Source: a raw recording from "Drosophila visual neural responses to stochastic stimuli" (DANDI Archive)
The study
The authors imaged neurons of the motion-detection circuit in the optic lobe of living fruit flies viewing visual stimuli. They altered ion channel expression in single cell types to ask how the timing of inputs sets speed tuning. T4 (light edges) and T5 (dark edges) are direction-selective; T4 receives excitation from Mi1 and Tm3 and inhibition from Mi4 and the amacrine cell CT1.

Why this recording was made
It is one of many, not chosen for what it shows, and may be uneventful. This female fly has CT1 synapses blocked by tetanus toxin (T4T5_GC6f_CT1_TNT). T4 and T5 carry GCaMP6f, brighter when calcium rises; two-photon, 930 nm. Left: fluorescence, fixed contrast. Right: dF/F against each pixel's 25th percentile in this clip, -42.1% (black) to +560.8% (white), dim pixels damped. The clip covers 0-59.69 s in 195 frames, about 0.31 s apart, each averaging 4 raw frames (1-780 of 12762). Times assume 13 Hz; a header says 3 Hz, taken as an error. Stimulus content and times, and scale, are not stored. Stored motion correction can leave black margins and jumps; stripes or uniform flicker are probably stray stimulus light. Smoothed 1 px, enlarged 2x; bleaching uncorrected; possibly rotated or mirrored.
Question for this clip: does the GCaMP6f signal change during the minute, and if so where and when?

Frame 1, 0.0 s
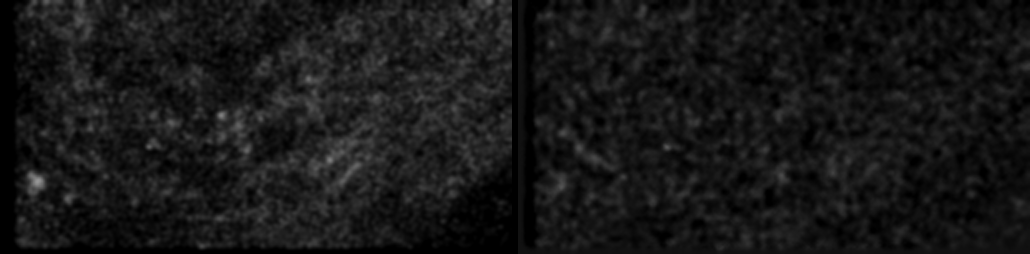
T4 and T5 neurons of a living fly sit at or near resting calcium as the clip opens: GCaMP6f is dim across the neuropil, and dF/F lies close to baseline almost everywhere, including the close-up. The exceptions are a short oblique streak and a few specks at one end of the field, where a few neurites may hold slightly raised calcium, though noise or tissue movement could do the same.

T4 dendrites in the medulla and T5 dendrites in the lobula compare inputs from neighbouring points in visual space. Their axons carry the result to four lobula plate layers, one per preferred direction. In T4, Mi1 and Tm3 supply excitation, while Mi4 and CT1 supply inhibition that helps suppress unpreferred motion; CT1 also contacts T5. Depolarization opens voltage-gated calcium channels, so GCaMP6f reports activity with a lag of some hundred milliseconds or more.

Here tetanus toxin cleaves synaptobrevin in CT1 and stops its vesicle release, testing how motion responses fare without that input. The faint mesh, oblique strands and brighter puncta are probably packed neurites and terminals, perhaps in the lobula plate, and the dark corner probably lies outside labelled neuropil. Without stimulus times, quiet cells could mean a blank screen or simply no preferred motion.

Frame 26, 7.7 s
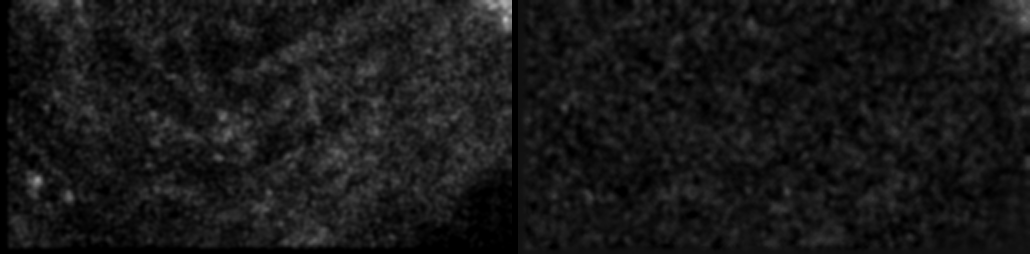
After a brief opening rise, T4 and T5 processes settle near resting calcium, with no travelling wave. At 0.3 to 0.6 s fluorescence lifts by about 16% across the neuropil, with a few brighter specks at the far end, and is back by about 1.5 s. The unlabelled dark corner does not brighten, so stray light is unlikely; many cells may have been weakly driven, though an effect of recording onset would look similar.

The opening oblique streak is gone by 1.2 s. Because it fades along with this general rise it may have been raised calcium, but the first frame also had the widest correction margin, so displaced tissue remains possible. Beside the two persistent puncta the faint dF/F patch fades while the puncta remain, so they are probably steadily bright structures rather than active sites.

One later candidate is a patch at the field's edge, across the neuropil from the dark corner, faint in fluorescence early on and clearly brighter at 7.7 s. A few terminals there may be admitting calcium, but a bright structure sliding into the plane would look the same. With CT1 release blocked, this quiet suggests that losing that inhibition does not by itself keep these cells strongly active.

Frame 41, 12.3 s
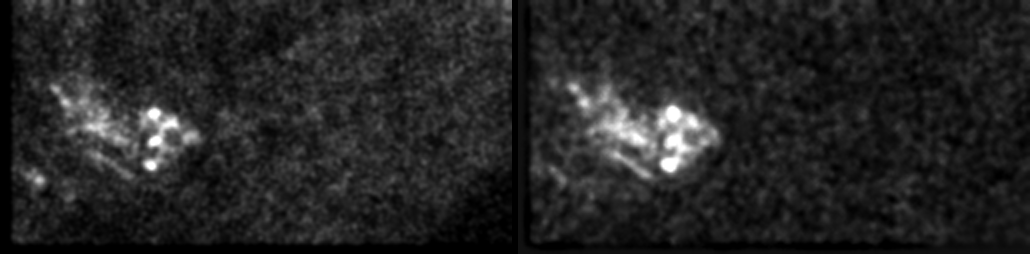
A group of T4/T5 processes at the far end of the neuropil is now strongly active, the first strong calcium response of the clip. From 8.3 s fluorescence rises by about a fifth across the neuropil while the dark corner barely changes, and weak dF/F streaks appear along oblique neurites nearer that corner at 8.6 to 9.8 s. A small branched patch in mid-field lights at 10.2 s, peaks at 10.5 to 10.8 s and is almost gone by 11.4 s. This looks like weak drive of many cells before the main event.

The far-end site then appears at 11.7 s and is already intense at 12.0 s. At 12.3 s it dims while a cluster of round puncta just beside it, on the mid-field side, becomes brightest, with fine neurites between them. The puncta are probably terminals or axons in cross-section.

The persistent puncta nearby stay almost in place, so local calcium entry fits better than tissue movement. Because these neurons map visual space in order, this first hand-over could reflect a feature crossing neighbouring receptive fields. T4/T5 cells can evidently still be driven with CT1 release blocked. The new bottom-edge spots remain ambiguous, since the frame margins shift there.

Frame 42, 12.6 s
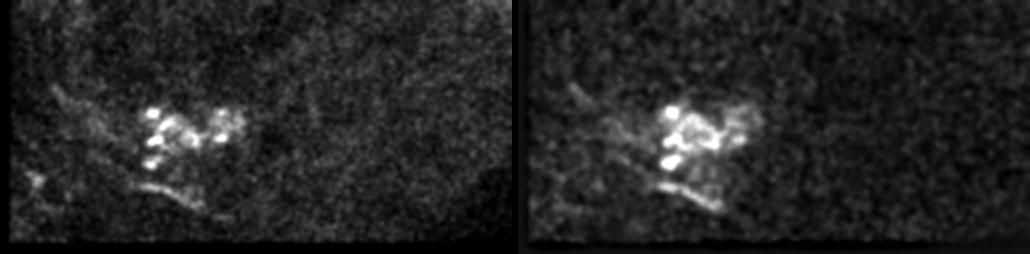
The active zone moves along the neuropil: T4/T5 processes at its far end lose most of their calcium signal within one frame, while neighbours toward mid-field gain it. The fine neurites there fade, but the three intense puncta stay bright and in place. Just beyond them, looped processes and a separate small cluster light up, and an oblique neurite brightens roughly in line with one that is now fading. Stationary puncta argue against sideways tissue drift, although a small focus change is not excluded.

This second step in the direction first taken between 11.7 and 12.3 s probably reflects neighbouring cells depolarizing in turn as a moving feature crosses their receptive fields. Voltage spreading within one neuron should be far faster. The loops may be terminals wrapped around unlabelled profiles. The fast fade suggests calcium is cleared quickly in these cells even without CT1 release. The weak mid-field patch of 10.2 to 11.1 s lit before the far end did, so it does not belong to this sequence.

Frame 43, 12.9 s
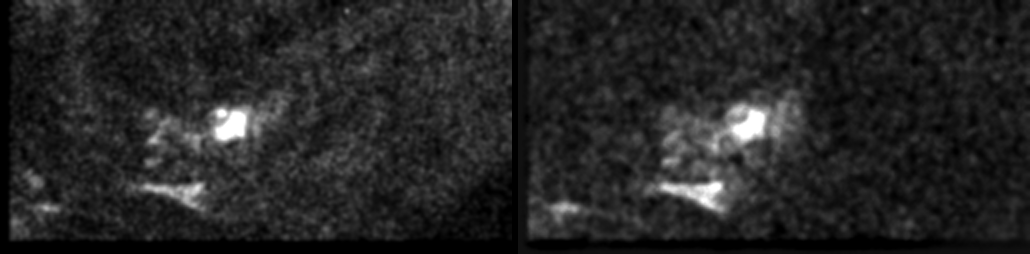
The active zone takes another step toward mid-field: the small T4/T5 cluster that was only moderately bright at 12.6 s now shows the strongest calcium signal in the view, while the looped processes and three intense puncta behind it fall to a faint trace. Those remnants stay in place, so tissue has not slid sideways, and the puncta were mostly calcium-driven rather than steadily bright. Weak dF/F just ahead of the cluster hints at the next processes being recruited.

Two steps in the same direction strengthen the idea of neighbouring cells being driven in turn by a moving feature, with CT1 release blocked. The oblique neurite stays active and now looks forked as a second arm brightens, perhaps a neighbouring process or another branch of the same cell. Its timing need not match the cluster's, because the two may belong to different cells. The puncta dim quickly even for GCaMP6f, so a small focus change could contribute.

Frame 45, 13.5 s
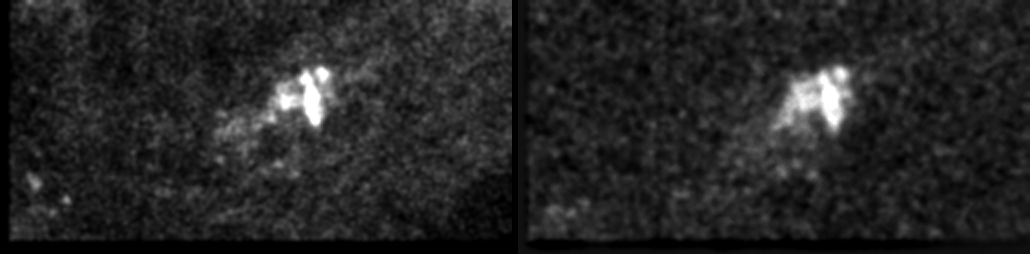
The wave of T4/T5 activity continues in the same direction. At 13.2 s the strongest cluster of 12.9 s has dimmed, and the processes just ahead, already faintly raised in dF/F, have brightened. By 13.5 s an elongated process and a round punctum farther on are strongest, the patch behind them remains moderately bright, and the earlier cluster leaves only a haze. A sharp front with a fading tail is what neighbouring cells would give if they depolarized in turn, with calcium and GCaMP6f relaxing behind.

That recruitment of the foreshadowed site strengthens the moving-feature reading, and several differently shaped structures lighting in place argue against one bright object drifting. The forked neurite fades over the same interval, while weak spots appear farther along, perhaps a second, fainter row following the same feature, possibly in another layer. Retinotopically ordered responses therefore seem to survive CT1 block, but one passage cannot show whether direction selectivity does.

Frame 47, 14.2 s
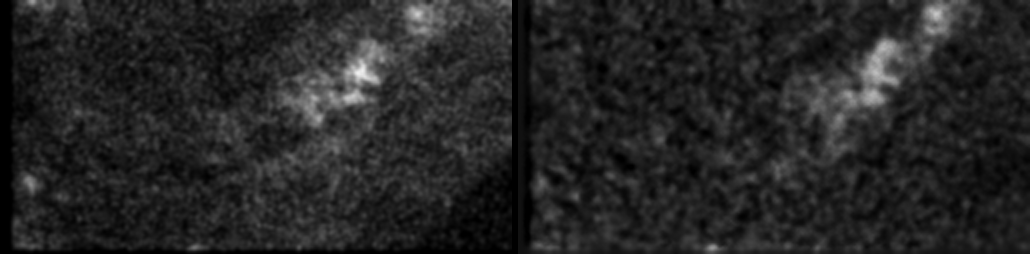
The wave of T4/T5 activity keeps its direction and nears the edge of the field, but its peak is weaker. At 13.8 s the elongated process dims into a looped profile with a bright tip, while a branched process just ahead gains calcium. By 14.2 s that branched site is strongest, the loop has sunk to a haze, and a separate patch has lit farther along the same line. The two sites are active together, so the front is now broader, as a feature driving several neighbouring cells would produce.

Weaker drive could explain the lower peak, but one of the two persistent puncta also fades as the frame margins shift, so a small movement or focus change probably contributes.

A thin oblique neurite appears at 13.8 s, runs toward the loop's bright tip and nearly vanishes by 14.2 s. The "second row" suggested earlier may therefore be axons supplying these terminals rather than another layer, though the connection cannot be traced.

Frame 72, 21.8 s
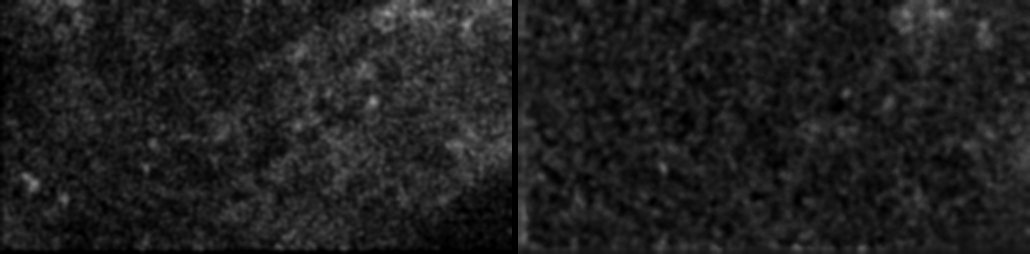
The wave runs on to the edge of the field, then the T4/T5 processes return to rest. At 14.5 s the branched site has already dimmed and the patch at the edge is by far the strongest, so the recruitment goes on for at least one more step. The edge patch loses about half its signal by 14.8 to 15.4 s and leaves a weak trace until about 17.8 s; the branched site is nearly gone by 16.6 s, and dF/F is almost flat by 19.4 s. With the driving feature probably past these receptive fields, pumps and buffers can clear the calcium. CT1 release is therefore not needed to end this response.

A small patch back near the earlier loop glows weakly between 16.3 and 17.2 s, which could be a brief second drive. From about 13 s the unlabelled dark corner has also brightened and stays so, and the tissue lifts with it. That shared lift is probably stray stimulus light, which would mean the cells now rest while facing a brighter screen.

From about 20.9 s a weak, broad rise returns at the same edge as the wave's last site. It may be renewed activity, though margin shifts leave it uncertain.

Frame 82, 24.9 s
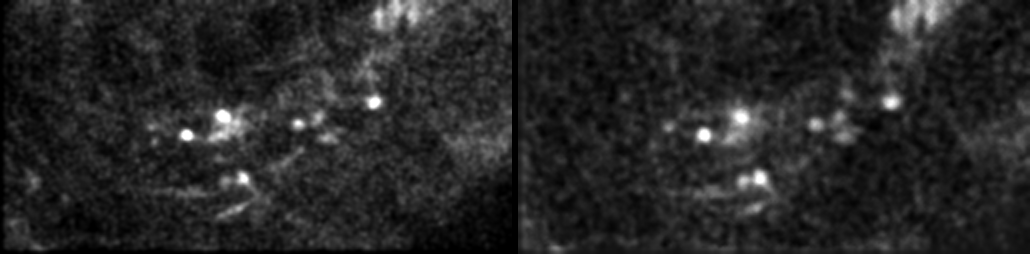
A second, broader bout of T4/T5 activity begins, recruiting several groups of processes instead of one compact front. The edge rise of 21.8 s persists and intensifies into a row of bright profiles, with a trail into the neuropil, so renewed calcium entry now looks likelier than a margin shift. Two mid-field spots light at 22.5 to 22.8 s, fade by 23.4 s and return in the same places at 24.9 s, as repeated drive of the same cells would look.

At the far end, a long oblique line appears at 23.4 s and seems to step toward mid-field by 24.3 s, with a diffuse patch lighting ahead. By 24.9 s both are gone, and intense puncta and oblique neurites are active farther along. This resembles the earlier wave's direction, but the mid-field spots fired first, so one feature cannot easily explain everything; several features or a patterned stimulus probably drive separate receptive fields.

The line could be a row of axons excited together, although a focus change might also reveal it. Strong responses recur without CT1 release.

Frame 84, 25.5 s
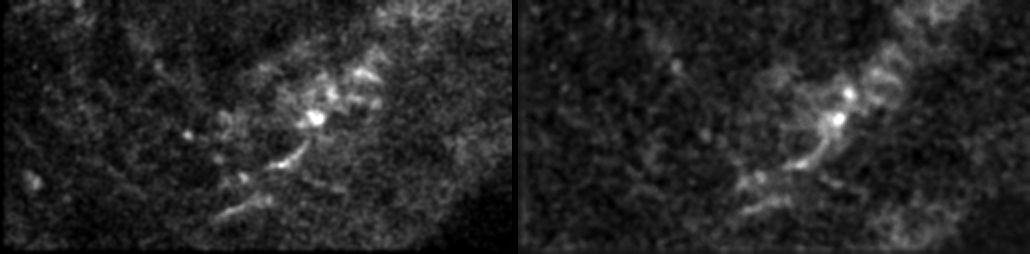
Activity in this second bout passes along the T4/T5 processes in the earlier wave's direction, now on a wider front. By 25.2 s calcium has fallen in the bright puncta toward the far end, while the lower pair and the sites ahead brighten. By 25.5 s that pair has faded too, the mid-field terminals are strongest, and looped processes nearer the edge have filled in. Neighbours rising as others fall in place fits a moving feature crossing successive receptive fields better than tissue drift.

An oblique neurite brightens along with the main punctum and, at 25.5 s, curves almost continuously into it. This strengthens the earlier guess that such strands are axons supplying these terminals, though overlapping cells could look joined.

The edge row weakens, so its drive was probably separate and earlier. A faint, diffuse rise beside the dark corner appears at 25.2 s and persists; activity or a small tissue shift could explain it. Ordered recruitment has thus recurred without CT1 release, but selectivity remains untested.

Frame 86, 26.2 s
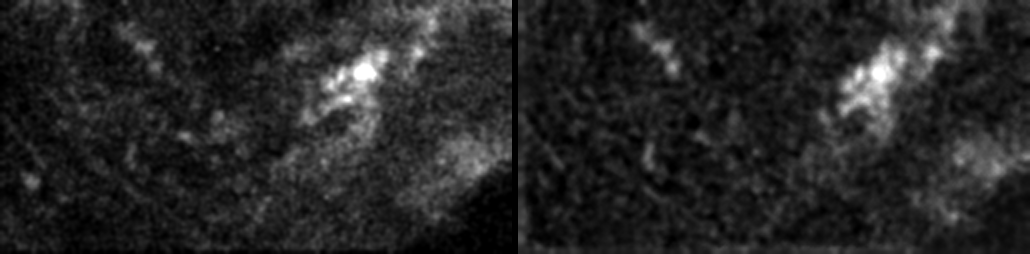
The second bout's peak reaches the looped T4/T5 processes nearer the edge, then concentrates there. By 25.8 s the two mid-field puncta and curved neurite have faded while the loop's tip and long processes brighten; by 26.2 s a compact cluster around that tip is strongest. The peak holds its place between these frames, so those cells may still be driven or calcium may still be accumulating in them. A beaded trail toward the edge brightens too, so part of the edge row is probably recruited again by this front.

The curved strand now looks forked and separate from the main punctum, which weakens the idea that it was one axon feeding that terminal.

A beaded row across the neuropil, only hazy at 25.5 s, also lights, perhaps cells in another layer or receptive field. The diffuse rise by the dark corner intensifies, favouring real activity, but one persistent punctum dims and shifts slightly, so a small focus change may contribute.

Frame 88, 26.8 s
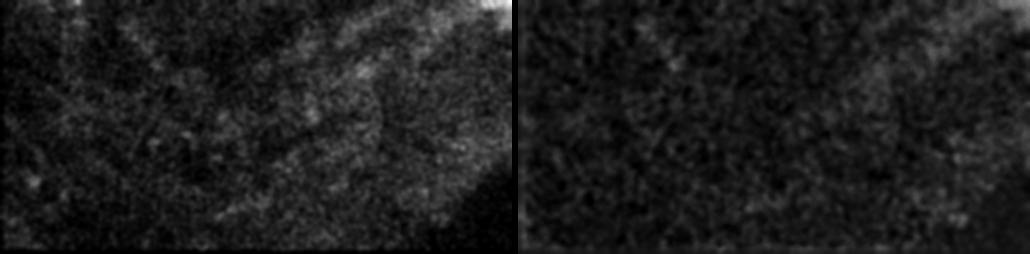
The second bout collapses: T4/T5 processes around the loop's tip lose about half of their calcium signal by 26.5 s and are near baseline by 26.8 s. The trail toward the edge falls too, but by less, so at 26.5 s it nearly equals the fading tip. The weight of activity therefore shifts toward the edge because the tip drops faster; no new site peaks farther out. The beaded row across the neuropil holds its brightness to 26.5 s before fading, which suits separately driven cells. The diffuse rise by the dark corner also weakens.

Calcium clearance with fast GCaMP6f decay could explain this, but the first wave left traces for a second or more, so a focus change may be hastening the fall. New bright spots at the frame margins and a faint strand low in the neuropil fit that, although the persistent punctum barely moves.

The edge patch opposite the dark corner returns and intensifies as everything else fades. Like its appearance at 7.7 s, this could be a bright structure entering the plane or the next cells being driven.

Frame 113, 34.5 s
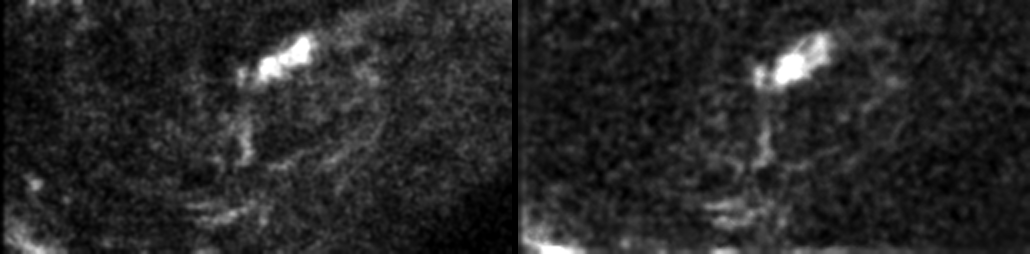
After the second bout, T4/T5 processes rest near baseline until about 32 s, then a different set is driven and a wave sets off from near the edge. The edge patch opposite the dark corner is nearly gone by 28.0 s, and a weak rise at 29.2 s has vanished by 30.8 s.

From 32.6 s calcium rises along a continuous band parallel to the neuropil border, strongest at 33.2 to 33.8 s, quite unlike the earlier clusters. It resolves into long parallel strands, probably neurites excited together by an extended edge. At 33.8 s a ring-like profile lights near the edge. At 34.2 s a larger cluster beside it, on the mid-field side, overtakes it, and by 34.5 s the ring has faded and that elongated cluster is intense. A thin process runs from it toward weaker curved neurites, the remains of the band. Neighbouring cells thus appear to be driven in turn, starting at the edge where the two earlier waves ended.

The persistent punctum barely moves, arguing against sideways drift. The dark corner starts to brighten by 34.5 s, as stray stimulus light would make it do. The bright patch at the far-end margin is ambiguous because the margins shift. Strong drive recurs after several quiet seconds without CT1 release, so activity remains episodic.

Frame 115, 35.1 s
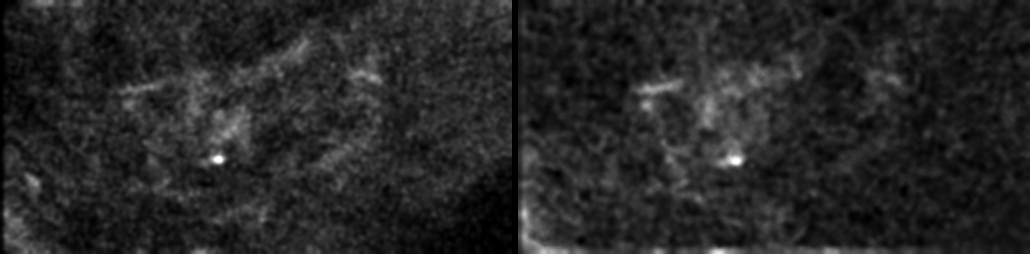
The activity of these T4/T5 processes moves off the mid-field cluster toward the far end of the neuropil, apparently opposite to the two earlier waves. By 34.8 s the big cluster has lost much of its calcium signal, while the smaller terminal beside it brightens, faint branches rise beyond it and an intense punctum appears below. By 35.1 s the cluster is a haze, and a short oblique neurite with a spot beneath it lights farther along. Successive drive of neighbouring cells by a feature moving the other way would fit, perhaps in another direction-tuned layer, but layers and stimulus are unknown.

The thin process becomes more continuous at 34.8 s and meets the smaller terminal, then both fade together. It is therefore more likely that terminal's axon than the big cluster's, as suggested earlier. The punctum, possibly an axon in cross-section, shrinks but stays in place, arguing against sideways drift. The far-end margin patch also dims, so a focus change may contribute.

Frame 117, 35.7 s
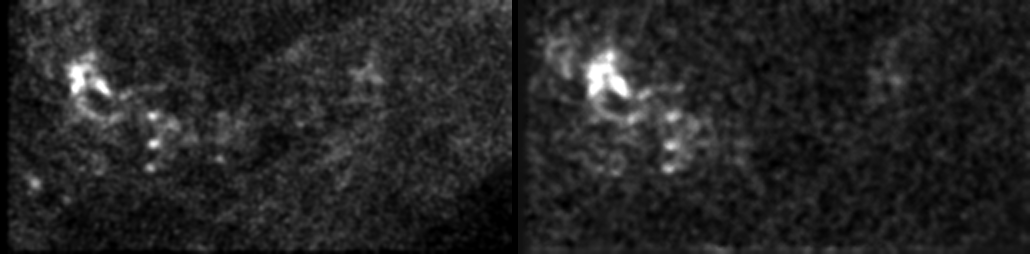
The opposite-going wave reaches the far end of the neuropil, where a tight group of T4/T5 processes becomes the strongest site. At 35.4 s the short oblique neurite brightens, and an intense profile and looped processes light just beyond it. By 35.7 s the neurite has faded while the cluster intensifies and an arc beneath it brightens around a dark core, probably an unlabelled profile wrapped by terminals. A faint patch farther out may be the next to be recruited.

A parallel hand-over accompanies it: the mid-field column of spots seen at 35.4 s dims, and a similar column of three puncta lights nearer the far end. These are probably corresponding axons or terminals in neighbouring retinotopic positions, driven in turn by one extended feature. The persistent punctum holds still, so sideways drift is unlikely.

Most of this wave's brightest sites lie in a strip beside and parallel to the one used by the earlier waves. Adjacent lobula plate layers carry different preferred directions in other flies (PMC5047565), so two differently tuned layers are a good guess. The column of three puncta is an exception: it coincides with the three intense puncta of 12.3 s, now more weakly active, so a few sites respond during both travel directions.

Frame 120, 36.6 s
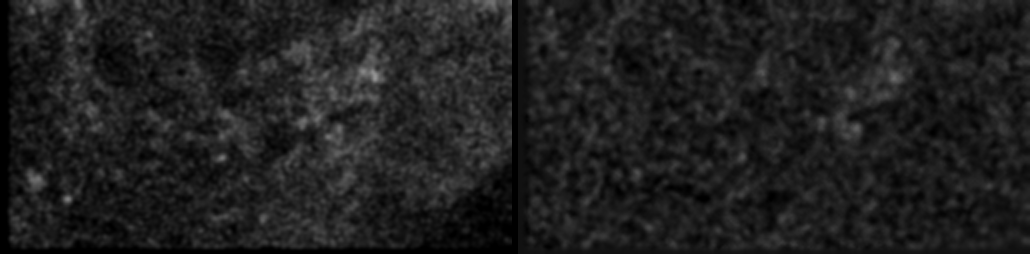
The opposite-going wave of T4/T5 activity runs off the far end of the neuropil and these cells return to rest. By 36.0 s the cluster around the dark core has lost most of its calcium signal, leaving a remnant in place, while processes beyond it, at the field's edge, become the strongest site. The faint patch suspected of being next thus lay on the wave's path, although the new peak is farther out. That edge site falls by about half at 36.3 s and is gone by 36.6 s, along with the column of three puncta.

The fall is quick even for GCaMP6f. A small focus change could add to it, but the persistent punctum barely moves. CT1 release again proves unnecessary for ending a response.

Meanwhile a weak calcium rise lingers between mid-field and the opposite edge. It was strongest at 35.4 s, so it accompanied the wave rather than following it, and by 36.3 s a second weak site nearer mid-field has joined it. These may be another group of cells, too weakly driven to assign a direction.

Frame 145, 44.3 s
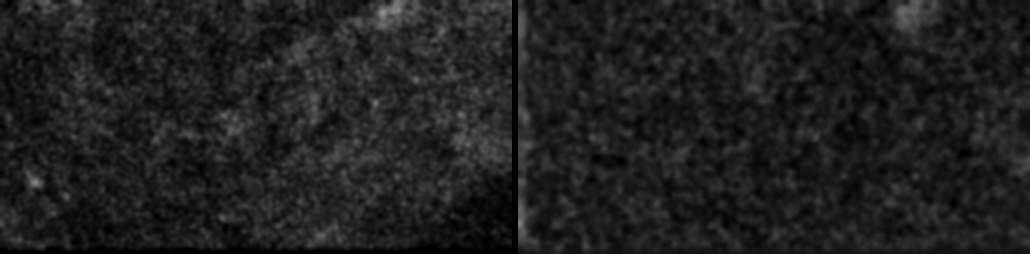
The T4/T5 processes mostly stay at rest, with only weak, scattered episodes and no new wave. Of the two faint sites left at 36.6 s, the one nearer the edge fades by 36.9 s, while the one nearer mid-field brightens briefly to 37.5 s and is gone by 37.8 s.

At 38.2 to 38.5 s a patch nearer the edge shows a weak calcium rise, and by 38.8 to 39.1 s a few oblique neurites toward the far end are slightly raised. The neuropil is flat at 40.6 and 41.8 s. The strongest event is a short neurite low in the field: it lights at 42.2 s, peaks at 42.5 to 42.8 s and has largely faded by 43.4 s, remaining in one place and spreading to no neighbour. Frame-margin artefacts accompany it, so a strand entering the plane is possible, but a briefly driven axon fits. At 44.0 to 44.3 s a compact patch lights faintly at the edge where the first wave ended.

The unlabelled corner stays brighter than at the clip's start, probably from stray light of a lit screen. If so, the cells rest while the screen is bright but nothing moves, as motion detectors should, and losing CT1 release does not make them tonically active.

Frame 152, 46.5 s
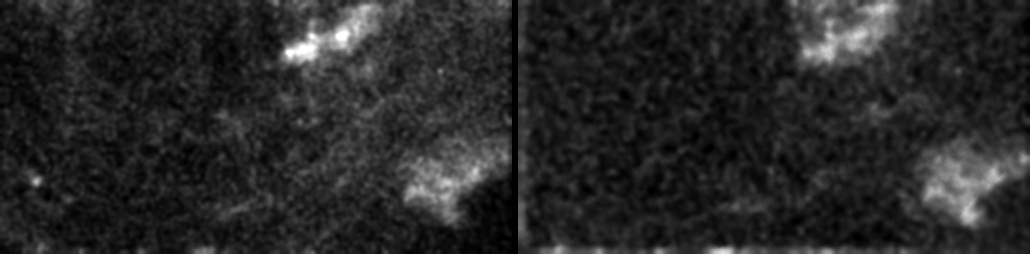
T4/T5 processes at two separate sites are driven almost together after a quiet spell. The edge patch of 44.3 s is fading at 44.6 s and gone by 44.9 s, too brief to interpret, and apart from a faint return of the low neurite at 44.9 s dF/F stays flat until 45.8 s. At 46.2 s calcium rises near that same edge and, more weakly, beside the dark corner. By 46.5 s the first site is an intense row of profiles, probably terminals, reaching toward mid-field, while the second is a broad patch that stops sharply at the unlabelled border.

Both grow inward from the field's edges in roughly parallel directions, while the tissue between them stays nearly silent. One feature could be driving two populations, perhaps in different layers, but separate stimuli would also fit. The row's extension matches the opposite-going wave of 33.8 to 36.0 s, though one step cannot establish direction.

The persistent punctum holds its place, and the strength of the rise beside the dark corner makes the fainter one there at 25 to 26 s likelier to have been real activity.

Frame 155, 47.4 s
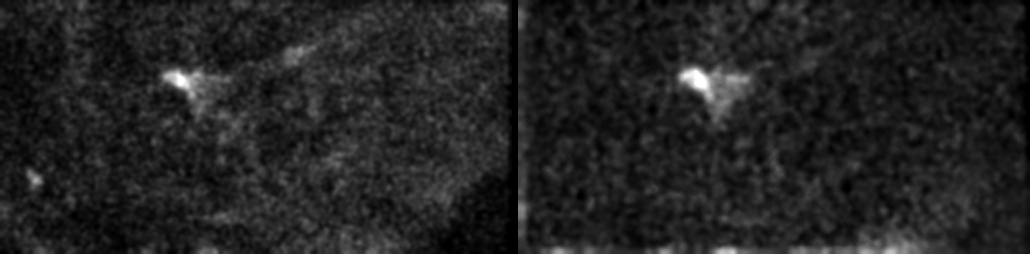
The opposite-going direction of T4/T5 activity now has clearer support: calcium rises pass from the edge row toward the far end of the neuropil. By 46.8 s the row's edge-side part has faded while its leading end becomes intense. At 47.1 s that end is also falling, and faint branched neurites appear ahead; by 47.4 s an intense profile, probably a terminal, stands there with a weaker fan of neurites behind it. The old site fades in place and the persistent punctum barely moves, so successive drive of neighbouring cells fits better than sideways drift.

The front is weak at 47.1 s. The feature may have been between strongly responding cells in this plane, though a small focus change could also dim it.

The patch beside the dark corner fades over the same second without an equally clear successor. A weak rise farther along the unlabelled border might continue it, but it touches the correction margin. Ordered travel in this direction therefore recurs without CT1 release.

